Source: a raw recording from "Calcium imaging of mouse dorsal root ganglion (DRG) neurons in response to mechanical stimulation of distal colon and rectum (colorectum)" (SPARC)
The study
The authors remove mouse colorectum with its spinal nerves and dorsal root ganglia (DRGs) still connected, keep them in warm Krebs solution, and image ganglion neurons while the colorectum is stimulated mechanically (distension, mucosal shear) and then chemically. The aim is to characterise colorectal afferents' responses and map their cell bodies across thoracolumbar and lumbosacral DRGs.

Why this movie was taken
It is one of many recordings in the collection, not chosen for what it shows. It films the L5 DRG of mouse 20201008 (saline group); the file name indicates graded colorectal distension (15 to 60 mmHg). VGLUT2 sensory neurons express GCaMP6f (brighter when calcium rises). "Lyr3" may mean a focal layer; this is not stated. Left: widefield fluorescence, reduced in size. Right: the same field aligned, showing local rise over baseline relative to surroundings (black none, white 8%), lightly smoothed; it hides field-wide changes, and movement, focus shifts, debris or dust can light it up. The 175 frames are one in 7 of 1225, so brief events may be missed. No time stamps, stimulus onset or scale; complete recordings in this series last about 30 to 35 s. Only a small share of a ganglion's neurons serve the colon.

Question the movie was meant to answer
Do any neurons in this ganglion change calcium during colorectal distension, and if so, where and when?

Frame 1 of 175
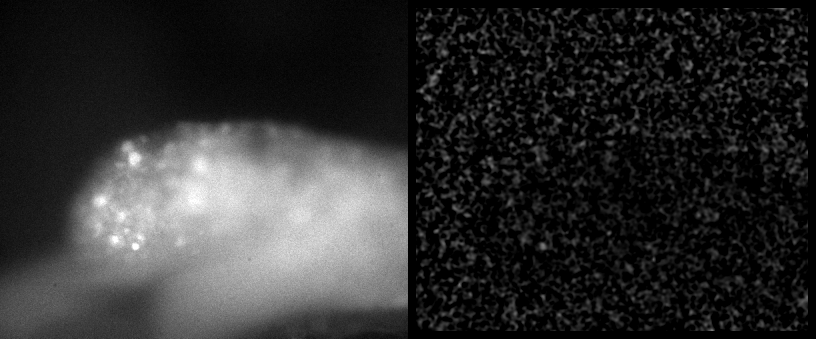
The L5 ganglion houses the cell bodies of sensory neurons, each sending one axon branch to peripheral tissue and another to the spinal cord. In colonic afferents, wall stretch opens mechanically gated channels in the endings, and spikes travel up the axon. When spikes invade the soma, voltage-gated calcium channels open and GCaMP6f brightens, so a soma reports traffic in its own fibre. Distension therefore asks which of these VGLUT2 neurons are wired to the colorectum and at what pressure they fire. Most L5 neurons serve the hindlimb and other somatic tissue, so few or no responders would be unsurprising.

At this moment the ganglion looks largely quiet. Discrete bright somata cluster at its rounded end, while the rest glows diffusely, probably from out-of-focus neurons and axons. Standing brightness alone does not mean firing: it also reflects GCaMP level, resting calcium, cell health and focal depth. The change map is mostly noise, equally present outside the tissue. One faint spot coincides with a small, bright soma at the lower edge of the cluster; that neuron may sit slightly above its baseline, but slight movement or defocus of so bright a cell could do the same. Whether distension has begun is unknown.

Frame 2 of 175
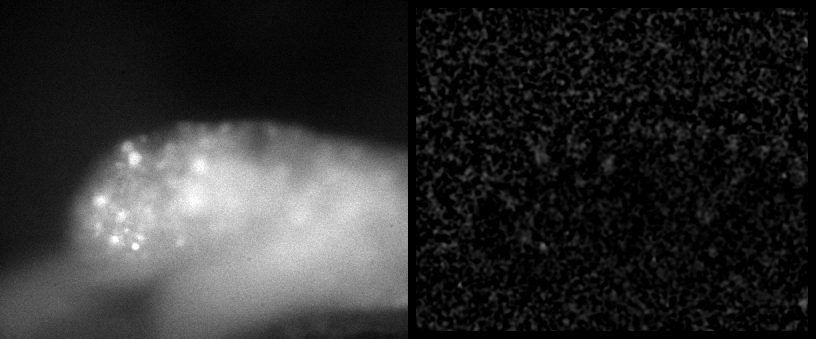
No neuron in the ganglion has clearly begun firing over this interval. The somata in the rounded cluster keep their brightness and arrangement, so there is no sign of the calcium entry that a burst of spikes in a colonic fibre would produce.

With less noise in the change map, faint patches now sit over several of the brightest neurons: one at the upper end of the cluster, another deeper in the ganglion, and the small lower soma noted before. The upper patch was already weakly present in the previous frame, so it is not a new response. Slightly raised calcium in several neurons at the start of the recording is possible, but bright cells sharing a weak offset is better explained by bleaching relative to the baseline or a slight focus shift. This also weakens the case that the lower neuron is individually active. A distension response should instead rise distinctly in particular somata.

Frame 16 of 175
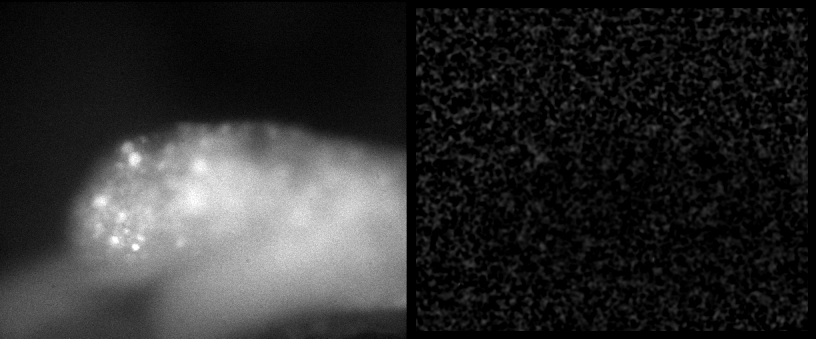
The ganglion rests at first, then near frame 10 begins to be jogged along its length, away from its rounded end. It shifts by about a fifth of a bright soma's width, slips back and forth, and is displaced again in the last frame. Aligned tissue looks still, but fixed dust slides against it. Two other distension recordings of this ganglion, and one from another mouse, show a shift starting at almost the same point; a mucosal-shear recording does not. The filling colorectum is therefore probably tugging its nerves, and this is probably the first and weakest pressure step.

No neuron answers with a calcium rise. The faint offsets over the bright neurons shrink together, as expected from bleaching, while GCaMP6f in these somata recovers within 1 to 2 s after a spike (PMC6513768). High-threshold muscular afferents, the only colonic class reported in L5 in that study, should stay silent at 15 mmHg.

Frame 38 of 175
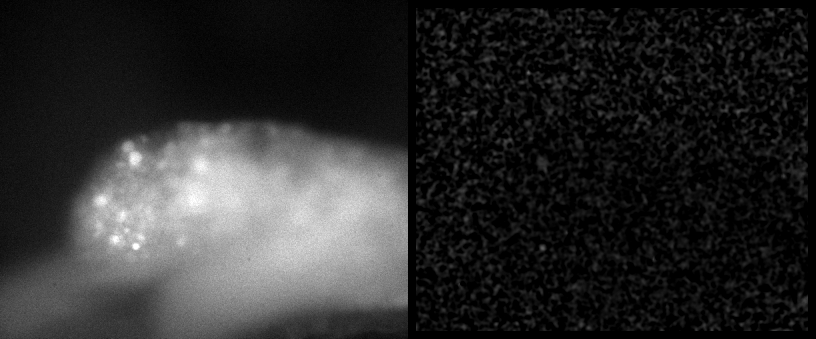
The ganglion stays displaced until about frame 31, then returns within a frame or two to its resting place. A held shift of some 20 frames, about 4 s in a recording of typical length, is close to the 5 s pressure steps this preparation is reported to use (PMC6513768). This therefore probably shows the first distension step holding and being released, read from the pull on the nerves.

No neuron shows a convincing calcium rise during the step or just after its release, so any low-threshold colonic afferent in view is silent or too weak to detect. The bright upper neuron's faint offset keeps declining slowly, from about 1.0% to 0.6% over its surroundings, which fits bleaching of a bright cell better than ongoing firing. The small lower neuron shows a faint point again in the latest frame. That is barely above the noise, and persistence or growth would be needed to call it firing.

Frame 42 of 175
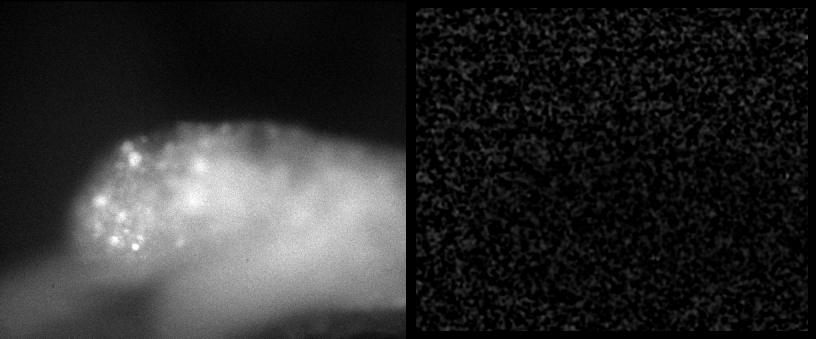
The colorectum probably receives its second pressure step: at about frame 41 the ganglion is displaced again, abruptly and slightly further than before, by over a fifth of a bright soma's width. The direction is much as in the first shift, so this looks like a repeat of the same pull rather than wandering drift.

No neuron begins a calcium response in the first fractions of a second. The small lower neuron's faint point, seen just before the shift, fades within a few frames. It preceded the pull, was barely above noise, and was more probably noise or a tiny movement of a very bright cell than a stimulus-driven spike. The upper neuron's offset is also little more than the surrounding flicker. If this is 30 mmHg, high-threshold afferents could now be recruited, so sustained loading of a soma over the next seconds is what to look for.

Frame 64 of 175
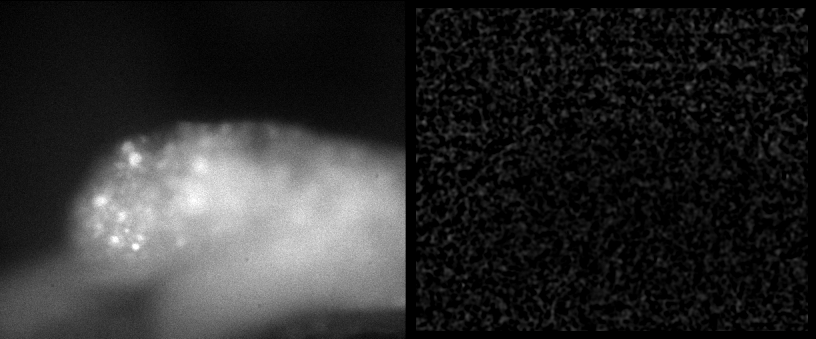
The ganglion stays pulled throughout this stretch, roughly 4 s in a recording of typical length, and creeps a little further, from about a fifth to a quarter of a bright soma's width. A pull that holds and creeps is what a distended, slowly yielding colorectum would exert on its nerves, so this is probably the second pressure step. A point that glows late over diffuse tissue toward the broad end, and the faint curved line along the rounded edge in the last frame, match no soma and fit tissue displaced against dust and dark bath.

No neuron answers this step. A high-threshold afferent firing steadily at 30 mmHg should load its soma within a second or so and keep it raised, yet no local rise builds. The bright upper neuron's offset no longer stands out, and the small lower neuron stays silent. Any colonic afferent in focus is below threshold or firing too little to detect.

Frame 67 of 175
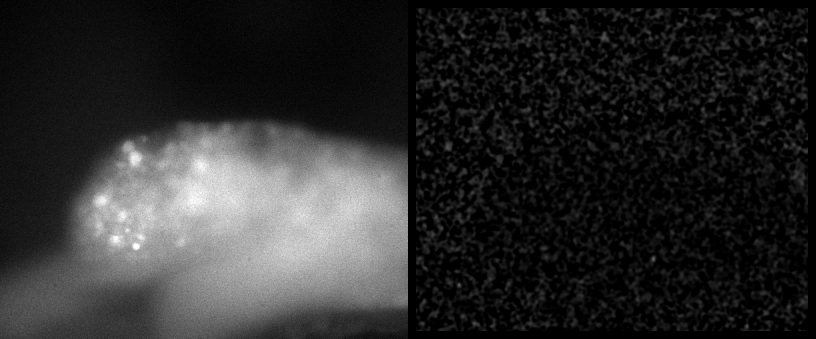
The ganglion springs back to its resting place at frame 65 and stays there, so the second pressure step has probably just been released. The return is complete within one sampled frame, much faster than the 1 to 2 s that GCaMP6f takes to recover in these somata (PMC6513768), which marks it as mechanical.

No neuron shows a calcium rise at the release. The clustered somata, including the bright upper neuron and the small lower one, hold their level, with no after-discharge and no decaying transient left from the step. Two faint points strengthen, one over a dark dust speck in the diffuse tissue and one over dim tissue outside the rounded end. Neither lies on a soma, and tissue changing place against fixed dust explains them.

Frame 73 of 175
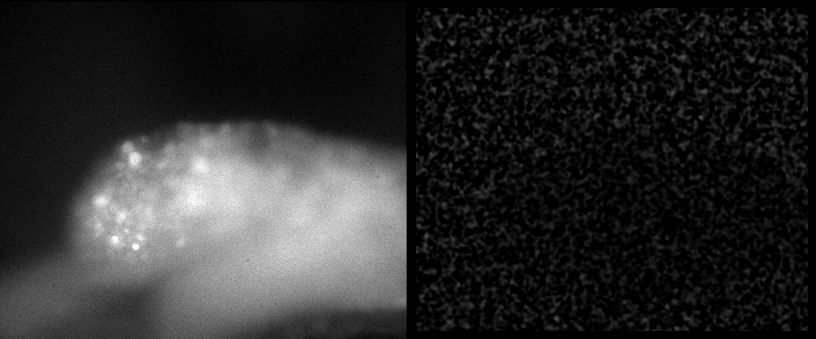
The ganglion rests for most of this interval, roughly 1 s in a recording of typical length, and then begins to move again in the last frame. The quiet stretch is probably the pause between pressure steps, and the new movement probably the start of the third, 32 frames after the second began.

No neuron begins a calcium rise. Both the bright upper neuron and the small lower one hold their brightness. With the tissue still, this pause is a clean look for after-discharge, and none appears, which further argues against any focused soma having been driven by the second step. The points over the dust speck and outside the rounded end weaken while the ganglion is at rest, as expected if they report its position.

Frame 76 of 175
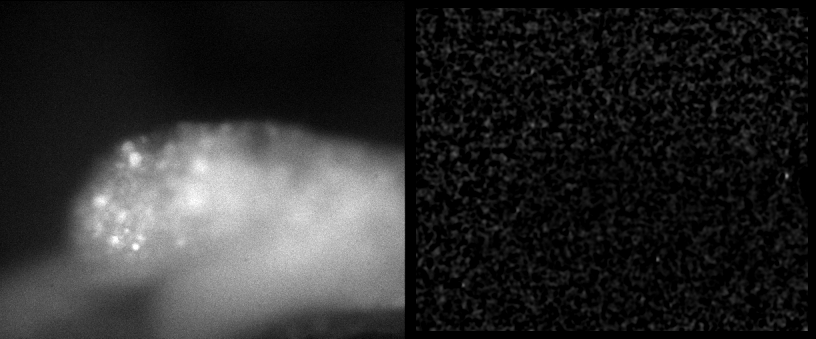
The colorectum is probably on its third pressure step, 45 mmHg if the steps follow the reported series (PMC6513768). The ganglion shifts in the same general direction and holds, now by about a third of a bright soma's width, further than in either earlier shift. Growing displacement with each repeat is what rising pressure should do to nerves anchored in the gut wall; bath flow or drift would have no reason to grade it.

Several faint points appear together over dust specks beside the diffuse tissue, outside the rounded end and in empty bath, rather than over somata, so they report this movement. The clustered somata, including the bright upper neuron and the small lower one, show no local rise in the first half second. Most spiking high-threshold afferents should be above threshold by now, so the silence becomes more informative if it lasts.

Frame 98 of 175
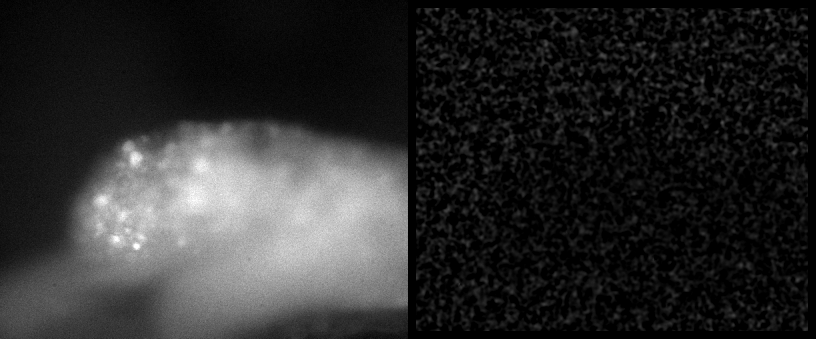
The ganglion stays displaced at about the same distance for some 23 frames and is back at rest by frame 98, so the third pressure step probably holds and is then released. Its length matches the second shift, and the repetition makes a timed distension much likelier than drift or bath flow. The points over fixed dust waver while the pull lasts and vanish together with it, as movement should.

No neuron gives a distinct calcium response. Bright somata at the rounded tip sit about 1.3 to 1.6% above their resting level during the pull and fall back together at its release. Several cells changing in step with position, along with the glow between them, indicates a small tilt or focus change rather than firing. The bright upper neuron shows no such change. Sustained discharge at 45 mmHg in a well-focused soma would probably have shown, so none seems to be a strongly driven colonic afferent.

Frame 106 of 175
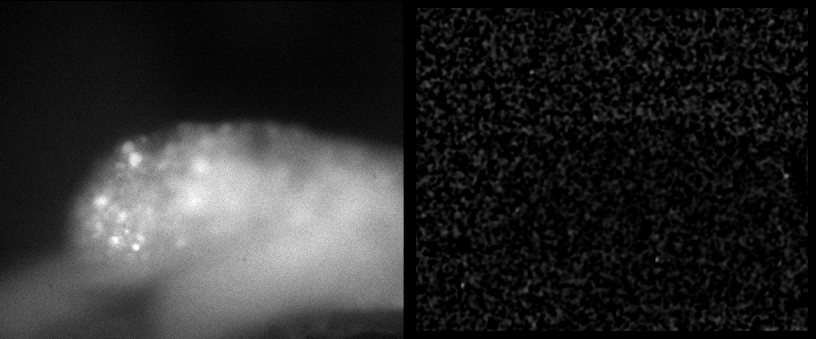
The ganglion rests for about 1.5 s and is then pulled abruptly again in the last frame, nearly half a bright soma's width. This is the largest shift so far and probably starts the fourth pressure step, 60 mmHg in the reported series (PMC6513768). It begins 33 frames after the third, and the equal spacing and rising size fit graded distension of the colorectum far better than intermittent bath flow.

During the rest no neuron shows after-discharge. When the pull arrives, points light up over the dust speck, outside the rounded end and over empty bath, where there are no somata to fire. The bright upper neuron and the small lower one show no local rise at this onset, but one frame is too short for a spike train to load a soma visibly.

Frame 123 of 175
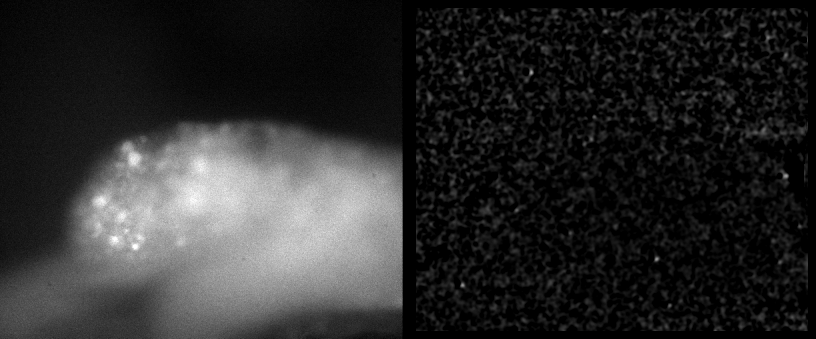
The ganglion stays pulled and creeps on to about half a bright soma's width over this interval, roughly 3 s in a recording of typical length. The colorectum is therefore probably still held at its highest pressure. Points persist over dust and bath, and a faint streak grows along the tissue's upper margin, well away from the rounded cluster, where the displaced edge meets dark bath.

Somata at the rounded tip are about 1.5 to 2.5% brighter than in the preceding rest, but they stepped up at once with the pull, together with the tissue between them, while the bright upper neuron stayed level. A tilt or focus change explains that better than several colonic afferents firing in unison. No single soma adds a rise of its own. High-threshold muscular afferents, the class reported in L5 (PMC6513768), should be most active now, so few or none are probably in clear view. A weak response in a tip soma could still hide under the movement.

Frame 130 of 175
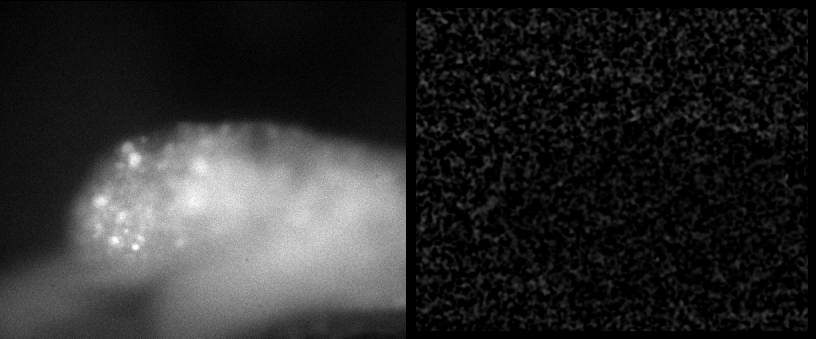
The pull on the ganglion is being let go: it stays fully displaced until about frame 129 and has travelled over half of the way back in the last frame. The shift has lasted about 24 frames, like the second and third, so this is probably the release of the highest pressure step. The points over dust and bath fade almost together with it.

No neuron shows a calcium transient, either late in the step or at its release. The tip somata that brightened with the pull begin to dim as the ganglion moves, which ties that brightening to position rather than to spikes. A very faint, diffuse patch wavers at the rounded end's outer margin, beside the cluster. It has no soma outline and changes while the tissue is moving, so edge movement or defocus is likelier than a deep neuron firing.

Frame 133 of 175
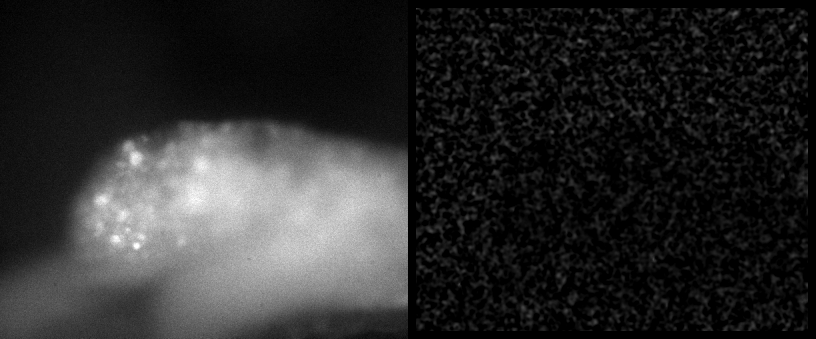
The ganglion completes its return and is at rest by frame 132, so the fourth pull has probably ended and the colorectum is no longer distended. The somata at the rounded tip drop by about 2% within two or three frames of the release and then stay level. The fall keeps pace with the movement and is shared by several cells, so it reflects tissue coming back to its earlier tilt or focus. Calcium cleared after firing would trail the movement for 1 to 2 s.

No neuron shows a decaying transient or after-discharge following the highest pressure. The bright upper neuron holds its level. The diffuse patch beside the cluster sinks into the noise as the tissue settles, which favours edge movement over a deep neuron. A barely visible speck outside the rounded end marks the earlier dust point and is not firing.

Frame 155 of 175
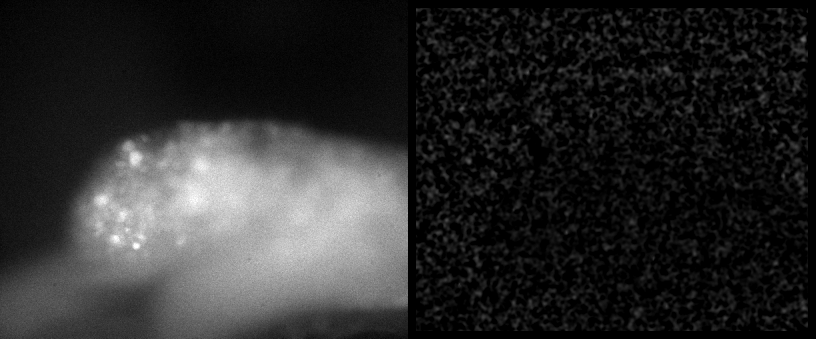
The ganglion is at rest after the four pulls, and none of its neurons shows a calcium rise over this interval, roughly 4 s in a recording of typical length. Apart from a one-frame jolt near the end, it stays in place, so the graded distension is probably over. Delayed or lasting discharge would be easy to see with the tissue this still; the somata throughout the cluster, including the small lower neuron, show none. A bright point at frame 135 lies just outside the upper margin and is gone almost at once, so it is probably floating debris.

From about the middle of the interval the flicker thins over the bright upper neuron. It now sits about 1% below its surroundings after starting about 1% above, and several other bright somata have slipped in the same way. A shared, slow decline through steps and pauses alike fits bleaching better than falling resting calcium, and it is the opposite of a distension response.

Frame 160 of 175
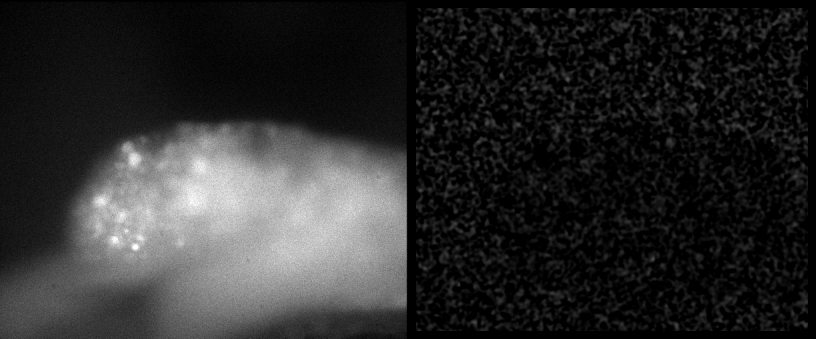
The ganglion twitches rather than shifts: it is displaced for single frames at 157 and again at 160, by up to a fifth of a bright soma's width, and is back in place between them. These jolts lack the abrupt onset and several-second hold of the four pulls, so they are probably not another pressure step. A brief contraction of the emptied colorectum, or vibration or flow in the bath, could cause them.

No neuron starts a calcium response with either jolt. The faint point over the dust speck in the diffuse tissue is present again, as expected for tissue moving past dust. The bright upper neuron still lacks any positive signal, which supports slow bleaching, though lower resting calcium is not excluded. The small lower neuron and the rest of the cluster show no local rise.

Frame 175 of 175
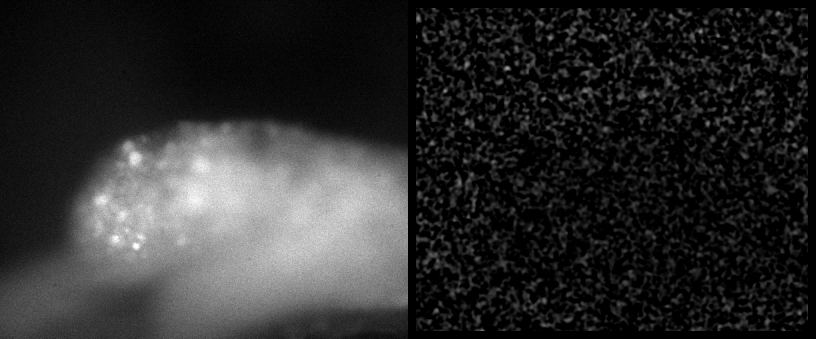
The recording ends without any visible neuron showing a convincing calcium response, although the colorectum was probably distended four times. Over this last interval, roughly 2.5 s in a recording of typical length, the ganglion is back in place and the clustered somata decline only slowly. The blank patch over the bright upper neuron wavers but recurs, and a similar one appears near another bright neuron at the rounded end; decline shared by bright cells favours bleaching. In the final frame flicker strengthens across tissue and empty bath alike, probably because less averaging is possible at the recording's end, so the faint streak at the rounded margin is not firing.

This movie thus identifies no colonic afferent. Few or none probably lie in focus: in earlier work only 7 of 791 colorectal afferents sat in L5, all high-threshold (PMC6513768). Frame skipping is a lesser worry, since a transient lasting 1 to 2 s would span several sampled frames. Sparse spikes, deep neurons, and rises in the tip somata that move or are nearly saturated could still be missed.

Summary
Sensory neurons in the L5 ganglion send one axon branch to the periphery and another to the spinal cord. In colonic afferents, wall stretch triggers spikes, and those invading the soma admit calcium that brightens GCaMP6f. Over this recording (about 30 to 35 s if of typical length) no visible VGLUT2 neuron showed a convincing rise. The ganglion nevertheless carried a mechanical trace of the stimulus. It was pulled along its length four times, each time further and each time returning: frames 11 to 31 (wavering until 16), 41 to 64, 73 to 97 and 106 to 130. The shifts grew from about a fifth to half of a bright soma's width, began about 32 frames apart, and the last three lasted about 24 frames. These are almost certainly the four distension steps, reported elsewhere as 15, 30, 45 and 60 mmHg for 5 s each (PMC6513768). Points over dust and bath lit up with the shifts and report movement. Bright somata lost signal slowly throughout, as expected from bleaching.

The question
No neuron detectably changes calcium with distension, so there is no responder to place. The "when" of the stimulus can be read from the shifts, so the negative covers four probable steps and the pauses between them. Somata at the rounded tip did brighten by about 1 to 2.5% in the later steps. They rose and fell at once with the movement, as a group, together with the tissue between them, which indicates tilt or focus change, not firing. Local transients of about 5% would have been found at most places tested and those of 3% at about half. The search was weakest in the tip somata, where movement adds noise and the small lower neuron is nearly saturated. Skipped frames matter less, because these transients last 1 to 2 s. Sparse firing, deep or unfocused neurons and field-wide changes could be missed, so the movie cannot show that L5 lacks colonic afferents. A near-empty result is expected: 7 of 791 colorectal afferents were found in L5, all high-threshold muscular (PMC6513768).

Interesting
1. The ganglion works as an unintended pressure gauge. Two other distension recordings of this ganglion show the same rising series of four shifts at nearly the same frames, an L5 recording from another mouse shows four shifts with similar timing, and a mucosal-shear recording shows none. The link to distension is therefore firm, though the exact pressures are inferred. Plotting displacement against the pressure record would calibrate it and supply missing onset times across the dataset.

2. The second and fourth pulls creep slightly further while held. Slow yielding of the colorectal wall or nerve is a plausible cause, with low confidence. Filming the colorectum's diameter alongside the ganglion would test it.

3. A few somata are much brighter than their neighbours yet never respond. High GCaMP expression, focal depth, or raised resting calcium in stressed cells could explain this. A depolarising high-potassium challenge would show whether they can still respond, and retrograde tracing from the colon whether any serve it.

